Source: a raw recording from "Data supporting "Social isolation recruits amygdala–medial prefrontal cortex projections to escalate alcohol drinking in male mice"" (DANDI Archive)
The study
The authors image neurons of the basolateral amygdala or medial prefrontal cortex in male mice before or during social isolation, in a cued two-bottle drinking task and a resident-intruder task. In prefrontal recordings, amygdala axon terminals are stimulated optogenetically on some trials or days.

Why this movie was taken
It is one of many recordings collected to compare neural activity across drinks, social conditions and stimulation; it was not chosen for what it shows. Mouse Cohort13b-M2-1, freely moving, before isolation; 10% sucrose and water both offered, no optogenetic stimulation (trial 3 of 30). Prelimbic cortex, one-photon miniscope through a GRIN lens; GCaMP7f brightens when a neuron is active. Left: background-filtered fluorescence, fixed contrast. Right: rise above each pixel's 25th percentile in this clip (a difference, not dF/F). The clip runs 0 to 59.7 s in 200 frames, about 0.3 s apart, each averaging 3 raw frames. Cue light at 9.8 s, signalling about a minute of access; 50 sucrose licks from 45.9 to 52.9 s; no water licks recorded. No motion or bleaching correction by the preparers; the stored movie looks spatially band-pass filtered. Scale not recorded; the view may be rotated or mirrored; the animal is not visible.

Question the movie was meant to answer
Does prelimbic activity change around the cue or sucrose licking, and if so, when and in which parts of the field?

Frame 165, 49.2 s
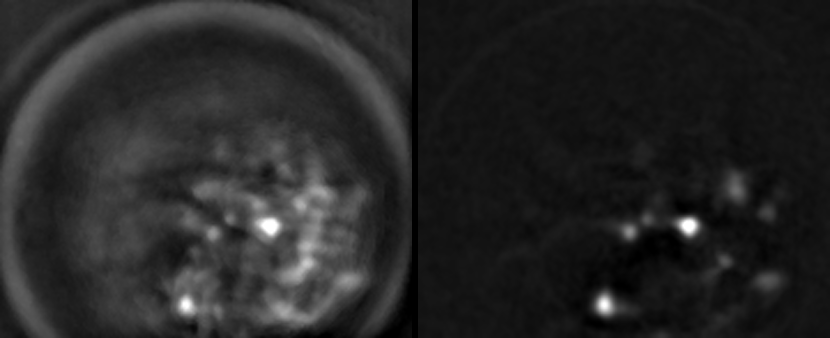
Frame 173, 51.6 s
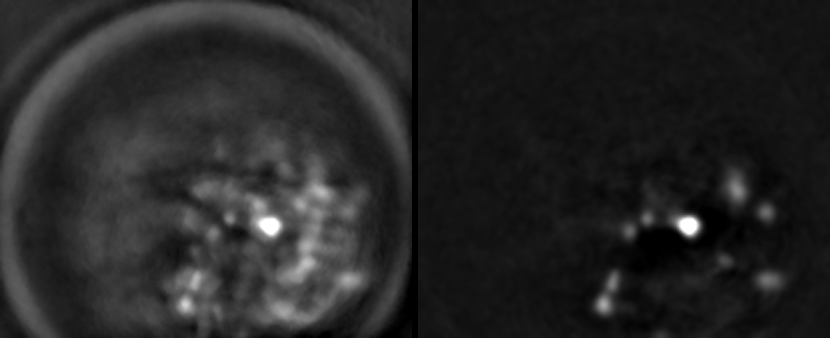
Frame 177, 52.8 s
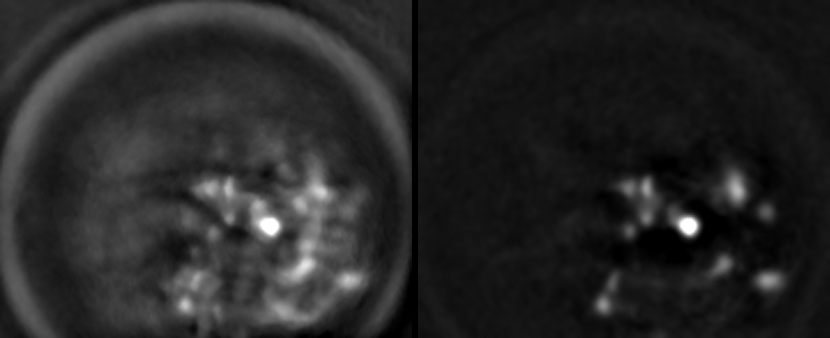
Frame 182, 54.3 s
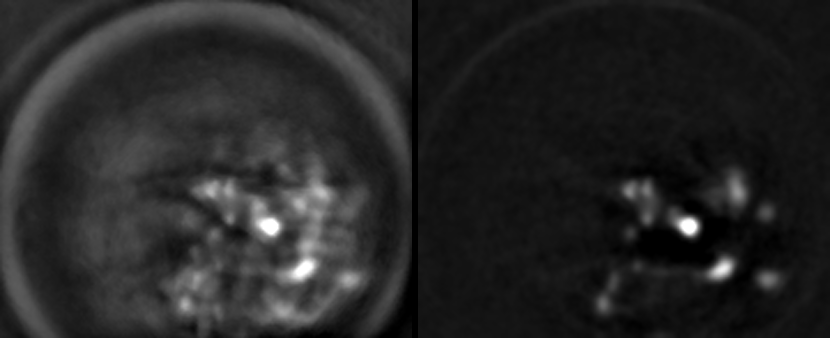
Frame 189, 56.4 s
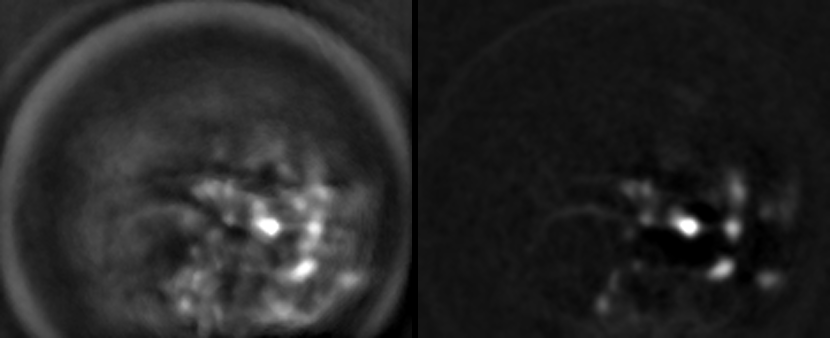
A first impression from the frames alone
Upper site active during licking lies on the apical axis of the neuron that fires after drinking: possible dendrite-first activation of one pyramidal cell. Seen: the upper site brightens from about 48.3 s, is already elongated toward the later soma at 49.2 to 54.3 s, and lies on the straight tapering band that joins that soma by 57.9 to 59.7 s. The soma itself is barely detectable until about 55 s. The notes favour two overlapping cells because the far end dims while the near end brightens. The alignment also allows one cell whose distal dendrite carried calcium during drinking, about 7 s before its soma fired. Known: pyramidal apical dendrites can generate local calcium events with little somatic firing. Inference: if this is one cell, input during consumption could prime a post-consumption output. Two stacked cells remain the simpler reading.

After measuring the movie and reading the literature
Probably two neighbouring cells, not one dendrite-first neuron
In one trial a spot brightened while a mouse licked sugar water and an aligned neuron lit up about two seconds after licking stopped, but the spot kept fading as the neuron brightened, so they are more likely two overlapping cells than one cell firing from its dendrite first.

During one sucrose bout (45.9-52.9 s), an elongated site brightens from 48.3 s and peaks at the end of licking. A round soma 37 display pixels below lights up at about 55 s, with a stem pointing at the fading site. The timing and alignment are real; drift is below one pixel. The question is whether this is one pyramidal neuron active first in its dendrite.

The tests that would decide it, a z-stack and the other trials, were not available. There is one soma event in this clip, so everything below rests on one event of one pair.

In that one event, the site's core and far half kept decaying smoothly to under 40% while the soma went from undetected to clipping. Only the edge facing the soma was held up. One spatial component leaves 38% of variance unexplained; two leave 3%. As a check on the method, another cell's process followed its soma at r 0.85-0.96 at three of four points, keeping about 20% of the soma rise at a similar distance. Here the excess at the core is about 8% of a clipped soma. That is not zero, and somatic events are known to fade towards distal dendrites (PMC6974354), so the test favours two cells without excluding one.

A second session of the same mouse gives partial support. A compact unit sits exactly on the upper site's coordinates and matches its footprint (r 0.94). But the soma's match there is ambiguous: its best-fitting unit is 12 pixels away, and an alternative pairing would leave the upper site elongated, not round. I therefore withdraw any claim that the soma was dark there. Under all pairings tested, the two ends show no fast coupling (high-pass r -0.23 to 0.11); across four rises of the candidate soma, the upper unit rose in one and the alternative in none. The shared slow rise (raw r 0.78), with the upper unit first by three frames, goes the other way.

Alignment is weak evidence: a random axis falls within 8 degrees of an active site 44% of the time.

Processing could contribute in limited ways. One-photon projection superimposes depths, which is the main reason two cells can look like one. Averaging three frames cannot create a 7 s lag. Band-pass filtering could hide about 3 units of early soma signal, and the clip ends while the soma is still bright, so its decay is unseen.

Two overlapping cells is the best account (about 80%, inferred); one cell about 7-8%. Separate bout-related responses (PMC3622888) and demixing of close neighbours (PMC5871355) are established, and the passages read of the source paper contain no dendritic analysis. Nothing new is left beyond an example of a known ambiguity.

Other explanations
A. One neuron, distal dendrite first (about 8%). For: alignment; a real stem; a small 3.9-unit excess at the core; somatic events often fade before distal dendrites (about 40% of them in PMC6974354), so lack of a distal rise is not decisive; upper unit rose 3 frames before the (302,232) unit in the other session, raw r 0.78. Against: points 1-5 above. Alignment is weak: with 12 active sites within 65 px, a random axis falls within 8 degrees of one 44% of the time. B. Same cell pair but shifted in the other session to (309,188) and (302,232), a near-common shift of (-10,-2) and (-12,+4). Then the upper site there is elongated, 21 x 12 px, and a round soma is not shown; footprint match is lower (0.88) and the local median images shift only 0 to -1 px. The two ends are still uncoupled (high-pass r -0.13). C. The upper site is a cell plus its own upward process, or two cells (about 10%, compatible with the main reading at the soma). D. Artefact (about 2%): sub-pixel drift; clipping affects soma amplitude only. Early soma signal of about 3 units could be hidden by the filter's negative surround: soma ROI -2.6, other spots at the same distance from the bright cell -4.1 to +15.4.

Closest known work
Nearest for the proposed mechanism: PMC6974354 (passages opened), soma/trunk/tuft imaging in V1 layer 5: almost all tuft events also appear at the soma, about 40% of somatic events fade towards the tuft. Same question; differs in two-photon, traced dendrites and area. Its first result counts against A, its second weakens my decay test. Nearest for the preferred reading: PMC5871355 (passages opened), CNMF-E demixing of close neighbours including mouse prefrontal data; and PMC3622888 (passages opened), rat mPFC spikes with 25.3% of bout-modulated neurons sensitive to bout onset and 6.8% to offset; differs in species, method and 200 ms windows. Abstract only: PMC13475495, PMC8277349. Left as new: nothing beyond one example of a known ambiguity.

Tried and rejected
Withdrawn from my first draft: 'the soma is dark in the other session' and 'the refutation criterion is met'; both depend on cell identity, which a check shows is open. Soma-ROI rises at frames 8 and 103: another unit. NMF as proof of where the process ends: not unique, soma component carries 0.29-0.52 at the upper site. Raw r 0.78 between the upper and (302,232) units: vanishes after high-pass. Control process in the other movie: r 0.6-0.87 at five of six points, -0.75 at one, weak signal. Landmark cells differ by up to about 9 px between sessions. Ridge orientation (90% within 0-20 degrees of horizontal) includes possible vessel and motion edges; supporting only.

